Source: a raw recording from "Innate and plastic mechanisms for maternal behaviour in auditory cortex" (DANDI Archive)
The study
Mouse pups away from the nest emit ultrasonic distress calls, and virgin females can learn to retrieve them while co-housed with a mother and litter. The authors imaged excitatory or inhibitory neurons in the auditory cortex of female mice during tones, pup calls and altered calls, to ask how much call sensitivity is innate and how experience and oxytocin shape it.

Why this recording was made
It is one of many from females at different stages of co-housing. This virgin (C57BL/6) was imaged 24 h after she first retrieved pups. Pitch-shifted versions of a pup call were played (the session label suggests call 71b, listed as prototypical, shifted by 3, 6 and 9 semitones); sound times are not stored. One grey panel shows in vivo two-photon imaging of a calcium indicator (not named) in excitatory neurons; cells brighten as calcium rises with firing. Frames are 0.256 s apart, for 59.14 s, an excerpt (raw frames 706-939 of 980). A 3-frame running mean (0.8 s) and slight smoothing blur fast changes. Contrast is fixed; motion and bleaching are uncorrected. Scale is unknown; the picture may be rotated or mirrored.

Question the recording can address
Do any cells change brightness during the excerpt, which ones, when, and together or separately, as distinct from whole-image movement or noise?

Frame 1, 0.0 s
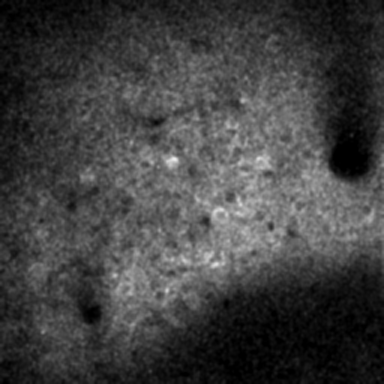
Excitatory neurons of the auditory cortex, probably in the superficial layers usually reached by two-photon imaging, lie here in a dense neuropil of dendrites and axons that also carries the calcium indicator. When such a neuron fires, voltage-gated channels admit calcium, the indicator brightens within a fraction of a second, and the signal decays over roughly a second as calcium is pumped out. Blood vessels contain no indicator, so the round void beside the labelled tissue is probably a vessel seen in cross-section, and the large unlit area may lie under a surface vessel or outside the labelled tissue.

In this virgin, one day after her first retrieval, pitch-shifted pup calls test how far a call can depart from its natural form and still drive these cells. Neurons tuned narrowly should respond to few versions, broadly tuned ones to many.

At the start, most somata barely stand out from the neuropil, as expected of sparsely firing cortex. One neuron shows a ring of cytoplasm around a dark nucleus, the usual pattern when indicator is excluded from the nucleus. Another soma is brighter and more filled; it may have just fired, or simply hold more indicator or resting calcium. A single frame cannot separate these; only a later rise or fall can.

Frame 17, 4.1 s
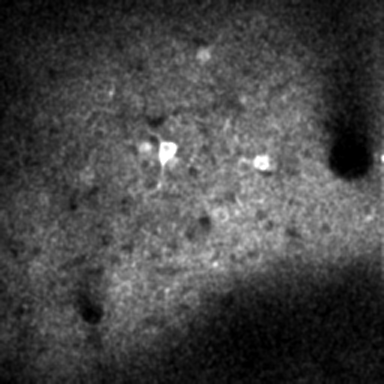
Several excitatory neurons fire here one after another, probably in bursts, while the surrounding neuropil rises only slightly. True movement comes first and looks different: near 1.5 s the tissue briefly leaves the plane, so the resting ring, the filled soma and the vessel-like line all weaken together, and all are back by about 2.3 s. By 2.8 s one neuron and its radiating dendrites have brightened. A second soma flares by 3.3 s and is already dimming at 4.1 s, when a teardrop-shaped, probably pyramidal neuron and a fainter, smaller neighbour light up almost together with a cell at the border of the field.

Calcium in the dendrites probably enters through voltage-gated channels opened by spikes travelling back from the soma. In the first neuron the dendrites fade while the soma stays faintly bright, as expected if thin processes clear calcium faster.

The filled soma did not flare; it remains beside the teardrop neuron, so its brightness more likely reflects resting calcium or indicator content. The firing could be call-evoked or spontaneous, although three cells starting together near 4 s suggests shared input.

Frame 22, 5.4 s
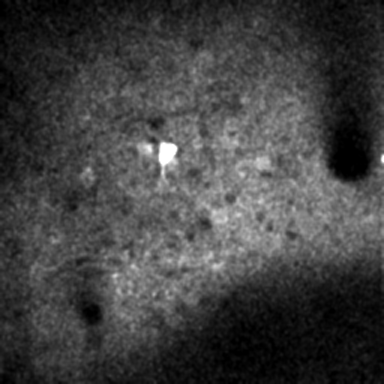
The teardrop neuron keeps its calcium high while the second neuron clears its own, so the two cells' activity has separated further. The second soma shrinks from a bright ring of cytoplasm at 4.4 s to barely above the neuropil by 5.4 s, a smooth decay expected once firing stops and pumps remove calcium. An isolated, faintly bright soma, probably the first to fire, also sinks into the neuropil.

In the teardrop neuron the dark nucleus is lost by 4.4 s and the soma remains at the display's ceiling. Continued firing, or slow clearance after a large burst, could sustain this; clipping hides the peak and any early decay. Its dendrites fade while the soma does not, which fits faster clearance in thin processes. However, the resting ring-shaped neuron blurs and a dark vessel-like line appears after about 4.9 s, so a small focus shift probably contributes. The filled soma beside it changes only modestly.

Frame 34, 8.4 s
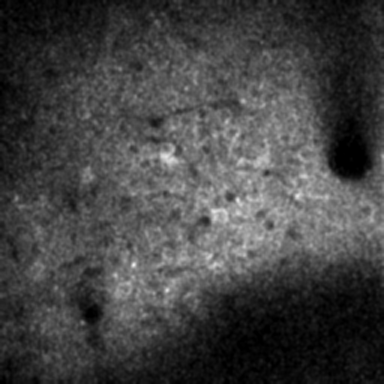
The teardrop neuron has stopped firing strongly and is clearing its calcium. It falls below the display's ceiling from about 6.4 s, and by 8.4 s only a faint ring of cytoplasm around its dark nucleus remains. The returning nucleus suggests that clipping and blurred light hid it earlier, rather than indicator filling it. Its fainter neighbour clears sooner, by about 6.4 s, probably after a smaller burst. The resting ring-shaped neuron is sharp again by 5.9 s, so defocus alone cannot explain this decay. The filled soma stays bright beside it, again favouring resting calcium or indicator content.

As the teardrop neuron declines, other processes become active. Two small spots near the unlit region and a branched process at the far edge of the labelled tissue peak together around 6.4–6.9 s, then fade. They are probably dendrites of neurons whose somata lie outside this plane, although a brief focus shift could contribute. Their shared timing could reflect common input, but these frames cannot tie it to a call.

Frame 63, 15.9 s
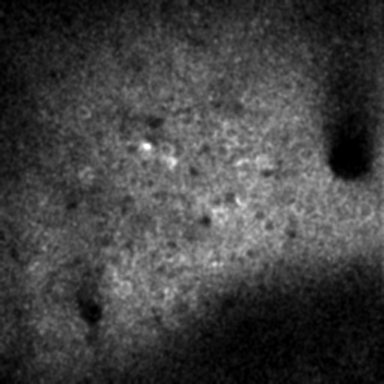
The teardrop neuron's small neighbour fires again, about ten seconds after its first burst, following several seconds in which no comparably strong transient stands out. It is absent at 13.3 s, begins to brighten by 14.3 s, reaches the display's ceiling by 14.6–15.1 s and is still bright at 15.9 s, though slightly smaller. The bright core lies in the same place as the soma that lit beside the teardrop neuron near 4.5 s, so this is a repeat by one cell rather than a new one. A burst of spikes admitting calcium faster than it can be cleared would explain the rise; clipping hides the peak.

The teardrop neuron responds too, but weakly: its ring of cytoplasm brightens around a dark nucleus from 14.6 s and fades by about 15.9 s, far short of its first transient. The two adjacent cells therefore probably share a drive but answer it with different strength. The general texture of the tissue does not change over this step, so refocusing is unlikely to cause either rise. The filled soma still shows no transient. Whether a call triggered this response is unknown, but two cells repeating together makes shared input more likely than chance.

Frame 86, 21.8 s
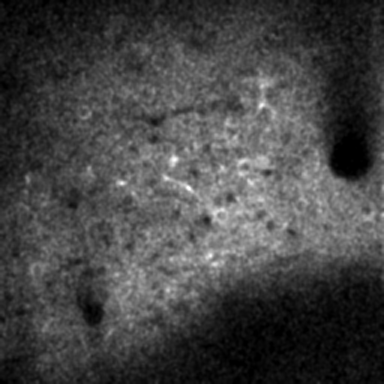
Activity now shows mainly in processes, probably dendrites of neurons whose somata lie above or below this plane. The teardrop's neighbour first adds a smaller second peak near 16.5 s, on top of calcium not yet cleared, and sinks by 17.9 s, so it probably fired a second, weaker burst. A few small spots and a short branched process then brighten at 18.9–19.7 s. By 20.7 s the branched process has faded, while a cluster of spots and an oblique process light up, then clear by 21.8 s. At that point a different, longer process below the filled soma and a branched one in another part of the tissue are bright.

Spots are probably dendrites cut crosswise, and lines dendrites lying in the plane. Calcium could enter through back-propagating spikes or local dendritic spikes; without the somata, these cannot be separated. The tissue texture changes between about 20 and 21.5 s, so a depth shift probably helps reveal or hide some of these processes. It is steady earlier, at 16–18 s, when the teardrop neuron's ring is lost, which therefore reflects calcium falling in that cell. The long process appeared faintly at 16.4–16.9 s, suggesting repeated activity.

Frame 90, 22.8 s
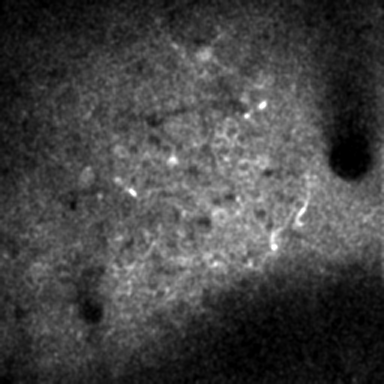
The first neuron to fire in this recording becomes active again while dendrites light up across the tissue. Between 22.0 and 22.8 s its soma brightens at the far edge with the same radiating dendrites seen near 3 s, about twenty seconds earlier. A curved, branching process near the unlit region and a short process across the tissue reach the display's ceiling, and the branched process gives way to two bright spots. The long process below the filled soma fades over the same interval.

So many processes rising within half a second suggests that several neurons, most with somata out of plane, were driven together, or that a few large dendritic trees were invaded by spikes. Calcium entry is the better explanation for most of it. The tissue shifted in depth between about 20 and 21.5 s, but from 21.8 to 22.8 s the unlabelled gaps, resting ring and fine texture hold as steady as in quiet periods. That earlier shift may still have set which processes lie in the plane, and small tilts could be missed. The teardrop neuron and its neighbour stay dim, so this activity is separate from theirs.

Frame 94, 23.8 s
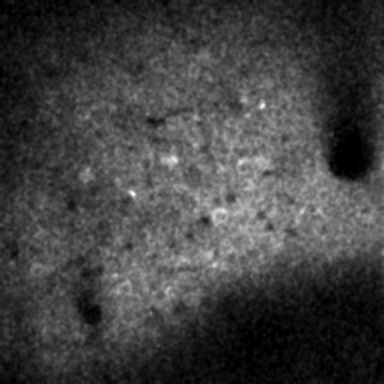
The dendrites and the far-edge neuron clear their calcium together, so the shared activity of the previous second ends. The first neuron's dendrites fade before its soma, which sinks toward the neuropil by 23.8 s, the same order as in its first transient. The curved process loses its lower end and bright tip by 23.6 s, leaving only a faint middle segment at 23.8 s, as expected if calcium load or clearance differs along a branch. The paired spots and the short process also shrink, but do not vanish.

A fall over about a second suits calcium extrusion after brief firing. The fine texture of the tissue changes only slightly in this interval, so a small depth shift may speed the loss of an oblique dendrite, but need not be the main cause. The resting ring-shaped neuron keeps its rim around a dark nucleus throughout, while brightly active processes beside it disappear.

The filled soma stays bright as a paler patch appears beside it, probably part of the adjacent teardrop neuron's resting cytoplasm rather than a new burst.

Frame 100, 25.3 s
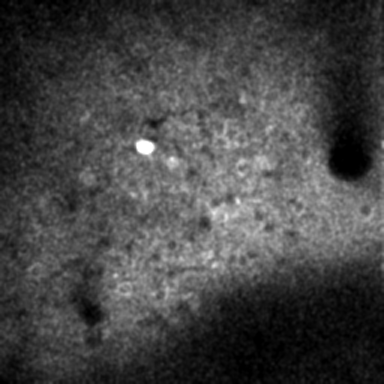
The teardrop neuron's small neighbour fires its third and strongest burst, driving calcium up throughout its cell body. After a faint hint at 24.3 s, the soma brightens sharply at 24.6 s, then widens at the display's ceiling and has not begun to fade by 25.3 s. Clipping hides its peak and nucleus; continued firing or slow clearance could sustain it. The bright core sits where it did near 4.5 and 15 s, so one cell has now begun to flare near 4, 14.5 and 24.5 s, at intervals of about ten seconds.

Such regular spacing suggests drive by a repeated event, most simply a sound, although sound times are not stored and a slow intrinsic rhythm could look similar. The teardrop neuron is silent this time, having fired strongly near 4 s and weakly near 15 s, so the two cells do not answer every event alike. If the events are versions of one call, that difference could reflect tuning or trial-to-trial variability.

The tissue texture shifts modestly around this onset and the paired spots fade. A shift that small would not make one soma so much brighter than its surroundings, and no population-wide response accompanies it.

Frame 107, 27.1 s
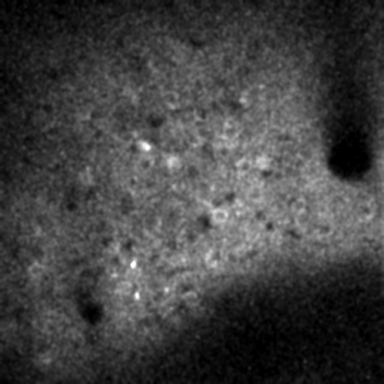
The teardrop's neighbour has probably stopped bursting and is clearing calcium. Its bright area shrinks steadily from about 25.9 s, leaving by 27.1 s only a small bright core with a dimmer extension. A smooth decline over about 1.5 s suits calcium extrusion after firing, and the texture of the surrounding tissue is steady over the same period, so refocusing is unlikely to explain it. Meanwhile another neuron, between the vessel-like line and the resting ring, brightens more modestly at 25.6–26.9 s and fades again.

As these fade, two separate spots near the unlit region brighten almost together: one is hinted at 26.9 s and both are bright by 27.1 s. They lie where two spots lit together near 6.4 s, so the same pair has now risen together twice. They are probably crosswise-cut dendrites, perhaps branches of one neuron whose soma is out of plane, or processes of two cells sharing input. On both occasions they follow a burst of the neighbour by roughly two seconds, which may be chance with only two cases.

The filled soma still shows no clear transient.

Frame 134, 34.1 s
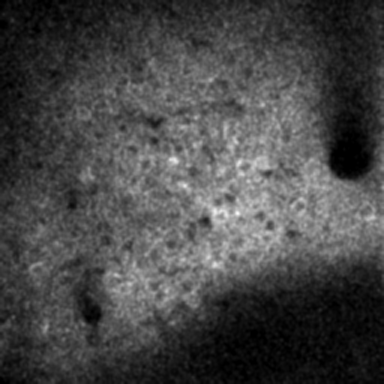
The imaged excitatory neurons settle into a quiet spell: earlier calcium signals clear and no comparably strong transient replaces them. The teardrop's neighbour has sunk into the neuropil by 28.2 s. Of the paired spots, probably dendrites, one is already weak then, while the other stays bright and becomes faint only by 29.4 s; both are gone by 30.7 s. The same spot outlasted its partner near 7–8 s, so the unequal decay is probably a property of the two processes, such as their calcium load or clearance rate.

The resting ring-shaped neuron remains recognisable and the tissue texture is steady, so a focus shift cannot explain the lull. The filled soma only flickers, with no sustained rise. In the last half-second the whole neuropil brightens by several per cent; this could be input arriving in many fine processes, but a change that small and uniform is not proof.

Such pauses fit sparse cortical firing. The neighbour's flares have been about ten seconds apart, and the lull falls in such a gap, so it could be silence between calls. Single spikes could also go undetected; in visual cortex, population imaging often catches under 10% of them (PMC8060029).

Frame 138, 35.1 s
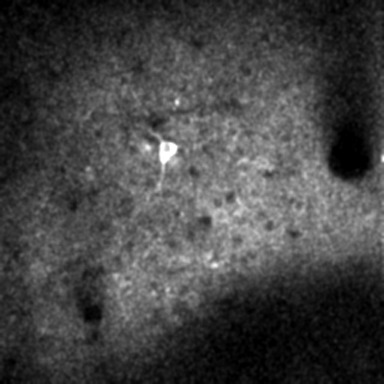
The quiet spell ends as the teardrop neuron, touching the filled soma, fires what is probably a strong burst. Its cytoplasm appears at 34.8 s as a ring around a dark nucleus, then reaches the display's ceiling by 35.1 s, with a long process running from its tapered end and a shorter one from the opposite side. Spikes travelling back into these dendrites probably admit calcium there too.

It does not fire alone. The spot beside it is its small neighbour, flaring for the fourth time and again about ten seconds after its last burst, though less strongly. The cell at the border of the field also brightens, as it did near 4 s. The same three cells have therefore started together twice, about 31 s or three of the neighbour's intervals apart, which points to a common drive. A repeated sound is the likeliest source, but its times are not stored.

Part of the long dendrite is visible by 34.6 s, before the soma, and an oblique process comes and goes; small refocusing could contribute. The tissue texture is otherwise steady, so calcium entry is the main cause. A spot farther off brightens briefly too. The filled soma does not flare.

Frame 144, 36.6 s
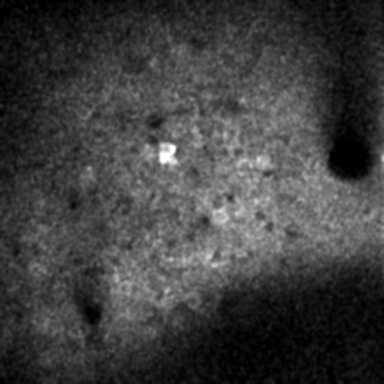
The teardrop neuron's burst peaks and then winds down, with calcium leaving its dendrites before its soma. The whole cell body is at the display's ceiling by 35.3 s, hiding the nucleus, and stays there to about 35.8 s. Both dendrites are still clear at 35.6 s but weaken from 35.8 s and are lost by 36.4 s. The nucleus reappears from about 36.1 s, and at 36.6 s the cytoplasm below it is still very bright. Thin processes have more membrane per volume, so pumps can clear them faster, as suggested in this cell's first transient.

The tissue texture changes little over these seconds, so only a small part of the dendritic loss is likely to come from the branches leaving the plane. The filled soma's slight rise beside the saturated cell could be its glow, and need not be firing.

The small neighbour, after a weaker burst, dims by about 36.4 s, before the teardrop's soma. The cell at the border of the field fades over the same second or so, while the distant spot is gone by 35.6 s. Cells that started together thus stop at different times, as expected if a shared input drives different numbers of spikes.

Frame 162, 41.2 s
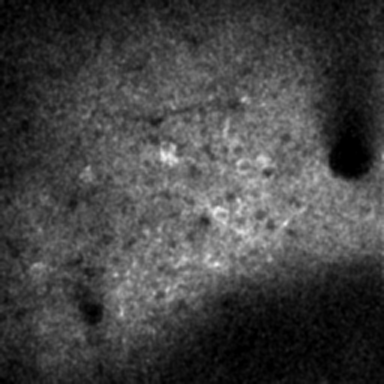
The teardrop neuron finishes clearing its large calcium load, then probably fires again in a smaller burst. Its cytoplasm dims to a faint ring by 37.4 s and sinks near the neuropil by 38.1–39.7 s, leaving the filled soma beside it. By 40.5 s the ring is bright again around a dark nucleus, and by 41.2 s it has partly faded. The resting ring and nearby dark gaps look similar at 39.7 and 40.5 s, which favours calcium entry over refocusing. The visible nucleus and quick fall suggest fewer spikes than before, though the vessel-like line strengthens at 41.2 s, so depth drift may exaggerate the fall.

Small spots, probably crosswise-cut dendrites, also come and go: one near the resting ring at 37.4 s, and a distant pair at 38.1–38.9 s. The resting ring blurs at 38.9 s, then shows one bright edge at 39.7 s, perhaps a crossing process rather than whole-cell firing. The oblique process at 41.2 s could be active or newly in focus.

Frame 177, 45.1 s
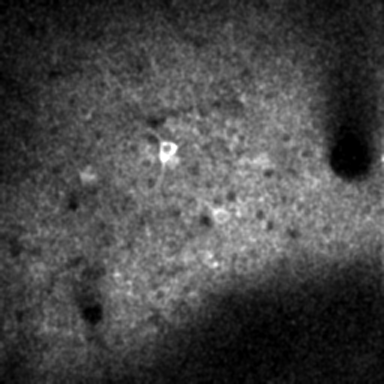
The teardrop neuron, after clearing its smaller burst by about 42.0 s, probably fires strongly again. Still indistinct at 44.5 s, it shows a ring of cytoplasm at the display's ceiling by 45.1 s, with a dark nucleus and a process leaving each end. Spikes travelling back from the soma would explain the dendritic signal. The resting ring, nearby dark gaps and the texture of the tissue persist, so calcium entry is the main cause. The cell at the border of the field rises at the same moment, and a faint glow appears in the small neighbour.

Between these bursts, a compact spot below the filled soma is bright at 42.0 s, larger at 42.5 s, then shrinks and is gone by 44.5 s. It lies off the course of the teardrop's dendrite, so it is probably a crosswise-cut process of another neuron.

The strong bursts near 35 and 45 s are about ten seconds apart, like the neighbour's flares, and the burst near 4 s and the weak response near 15 s fall in the same series. The smaller burst near 40.5 s lies halfway between, without the neighbour or the border cell, and may be spontaneous. Not every transient in this cell need be driven by a sound.

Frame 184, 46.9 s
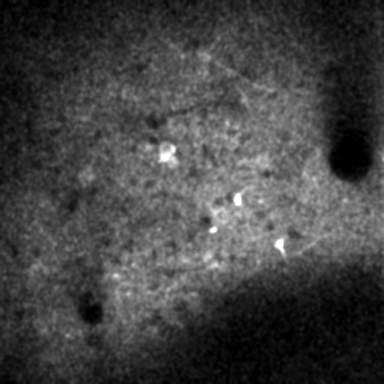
Activity passes from the teardrop neuron and its neighbour to a separate group of processes, probably dendrites of neurons lying mostly out of plane. The teardrop neuron fills to the display's ceiling by 45.3–45.6 s. The small neighbour peaks weakly at 45.3–46.3 s, its fifth flare at about ten-second spacing. The teardrop's long dendrite is nearly lost by 46.1 s, and its soma dims until the nucleus shows clearly again at 46.9 s. Faster clearance in thin processes fits, and the tissue texture shows no depth shift that would hide the dendrite.

Two compact spots, one near the resting ring and one by the unlit region, then appear together at 46.3 s, and a third, just below the ring, is clear by 46.6 s. Nearby dark gaps hold steady as all three grow, favouring calcium entry over refocusing; time-averaging may make an abrupt rise look gradual. They begin more than a second after the teardrop neuron, so they are not part of the same immediate response. Long thin processes also emerge near the unlit region and at the far edge, where they lie along the radiating dendrites of the first neuron. Branches of one neuron, or several cells sharing input, could explain the three spots' close timing.

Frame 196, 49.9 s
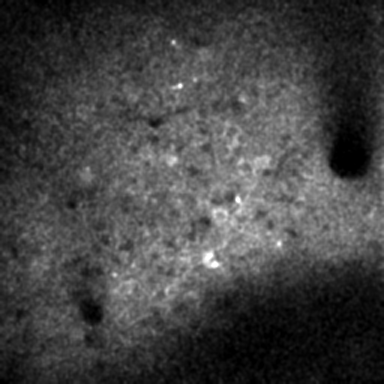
The three compact processes hold high calcium for about two seconds, then clear unequally, while the first neuron fires a third time and another probably begins near the unlit region. The smallest process weakens first and is lost by 49.4 s; the other two stay near the display's ceiling to 48.4 s and are only small points by 49.9 s. Sustained firing or slow clearance could explain the plateau, and unequal calcium loads the staggered decay. The tissue texture is steady, so refocusing contributes little.

At the far edge, processes converge on a soma that peaks at 47.9 s. Its position and branching match the first neuron, active near 3 and 23 s, so these processes belong to that cell rather than to the three spots. Its intervals, about 20 and 25 s, do not follow the ten-second series of the teardrop's neighbour, so its firing may be spontaneous. It fades before small spots, perhaps crosswise-cut dendrites, appear nearby at 49.2–49.9 s.

The newly active neuron is a faint ring at 48.9–49.4 s, then flares as bright cytoplasm around a dark notch, perhaps its nucleus. The resting ring hardly changes in that step, favouring calcium entry. The teardrop neuron clears by 48.9 s, leaving the filled soma.

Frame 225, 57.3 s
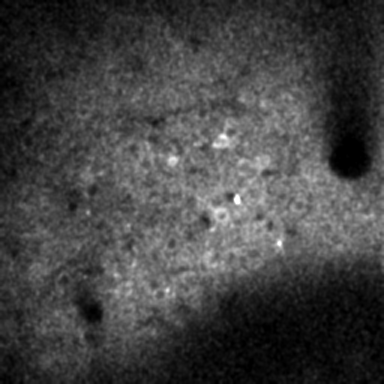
Activity passes from the neuron near the unlit region to the teardrop's neighbour, the returning compact processes and another soma. The neuron near the unlit region dims quickly by 51.2 s, but two small spots persist to 53.8 s and are faint by 54.8 s. They could be opposite parts of its cytoplasm or separate dendrites, so it may not be a soma. A branched process nearby is bright at 54.0–54.8 s and gone by 56.1 s.

The soma that flares at 55.8–56.3 s is the teardrop's small neighbour, firing for the sixth time and again about ten seconds after the last. The teardrop neuron itself stays dim. All three compact processes that lit near 46.3 s then return, from about 56.1 s; the two larger remain bright at 57.3 s while the one below the resting ring fades. On both occasions they follow the neighbour's onset by about a second, so they may be branches of one neuron or cells sharing a delayed input.

The tissue jolts in depth between about 55.3 and 57 s, as near 1.5 s, so focus could contribute to this return, although not to the steadier one near 46 s. By 57.3 s a neuron that brightened modestly near 26 s lights up around its dark nucleus.

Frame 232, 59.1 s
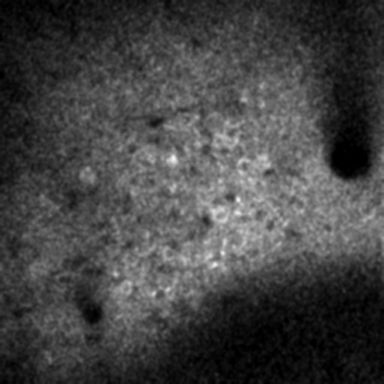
The last active neuron and the compact processes stop firing strongly and clear calcium together as the recording ends. The neuron that brightened around its dark nucleus dims steadily from 57.6 s and is only faint, broken cytoplasm by 59.1 s. Of the processes, the one below the resting ring is already lost, the one by the unlit region is nearly gone by 58.6 s, and the one beside the ring shrinks to a small point that survives to the end. A shared rise with unequal decay, the one below the ring failing first, repeats the pattern near 46–50 s and fits branches carrying different calcium loads, or cells sharing input.

The resting ring stays in place and the tissue texture has settled, so refocusing is unlikely to explain this loss. A faint round soma emerges across the tissue by 58.9 s and need not be firing.

Over the whole excerpt, most cells and processes flared at scattered times and no response filled the population. The exception is the teardrop's small neighbour, which flared six times about ten seconds apart, joined on some occasions by the teardrop neuron and the cell at the border of the field. Regular calls probably drove this group, but which pitch was played at each time remains unknown.

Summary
Excitatory neurons in this auditory cortex fire sparsely. Each burst of spikes opens voltage-gated channels and admits calcium that brightens the indicator, and pumps then clear it over a second or more. A few cells do so repeatedly. The small neighbour of a teardrop-shaped, probably pyramidal neuron flared six times, starting near 4, 14.5, 24.5, 35, 45 and 55.5 s. The teardrop neuron fired strongly with it near 4, 35 and 45 s, weakly near 15 s, and once alone near 40.5 s; its calcium faded from the dendrites before the soma in the large bursts. A cell at the border of the field joined near 4, 35 and 45 s. A neuron with radiating dendrites at the far edge fired near 3, 23 and 48 s, outside this series. Dendrite-like processes were active between and after: a pair near 6.4 and 27 s, many near 19–23 s, and three near 46–49 and 56–58 s. The field was quiet around 28–34 s and again near its starting state by 59.1 s.

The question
Yes, individual cells change brightness, some separately and some together. The clearest case is the teardrop neuron at 45.1 s: cytoplasm around a dark nucleus reaches the display's ceiling while the resting ring, dark gaps and fine tissue texture persist. The neighbour's third flare, at 24.6–27 s, is equally convincing. The teardrop neuron, its neighbour and the border cell start together three times, and three processes rise together near 46.3 s with the tissue steady. Whole-tissue depth movement is clearest near 1.5, 20–21.5 and 55.3–57 s, with smaller shifts near 5, 11–12 and 25 s. The activity at 22–23.8 s is mostly not movement. No population-wide response appears. Other work also finds that sounds strongly drive fewer than 5% of auditory cortex neurons at any instant, in awake rats (PMC2214813).

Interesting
The neighbour's flares, about 10.2 s apart, were probably driven by sound. In a recording of the same field a day later, a cell in the same position flared at nearly the same times counted from the start of recording for the five later flares, with the same two largest, although an earlier flare did not match. In another mouse hearing pitch-shifted calls, several cells flared on the same ten-second schedule, while a tone recording in this mouse, in another field, showed no such rhythm. A purely intrinsic rhythm would not be expected to align across days and animals. Confidence is high that the cell is locked to the recording schedule, and moderate that the drive is the call itself. Flares of very different size could reflect tuning to pitch, but the order of calls is unknown. The sound log, with silent trials, would settle both.

Three separated processes, two near the resting ring and one by the unlit region, rose together near 46.3 and 56.1 s, each time about a second after the neighbour, but decayed unequally. They may be branches of one neuron, or cells sharing input. Confidence is moderate that they co-vary, low about why, since the second rise came during a depth shift. Volumetric imaging to trace the branches would help.

The filled soma stayed bright without a clear transient while the teardrop neuron touching it burst repeatedly. Indicator filling the nucleus can impair a cell (PMC9699699), but a day later the soma in this position shows a dark nucleus inside a ring. Here the plane therefore probably cuts its cytoplasm off-centre. A quiet cell with much indicator or high resting calcium remains possible. Confidence is moderate that it lacks large transients, low about the cause. Targeted electrical recording and a structural marker could separate these.

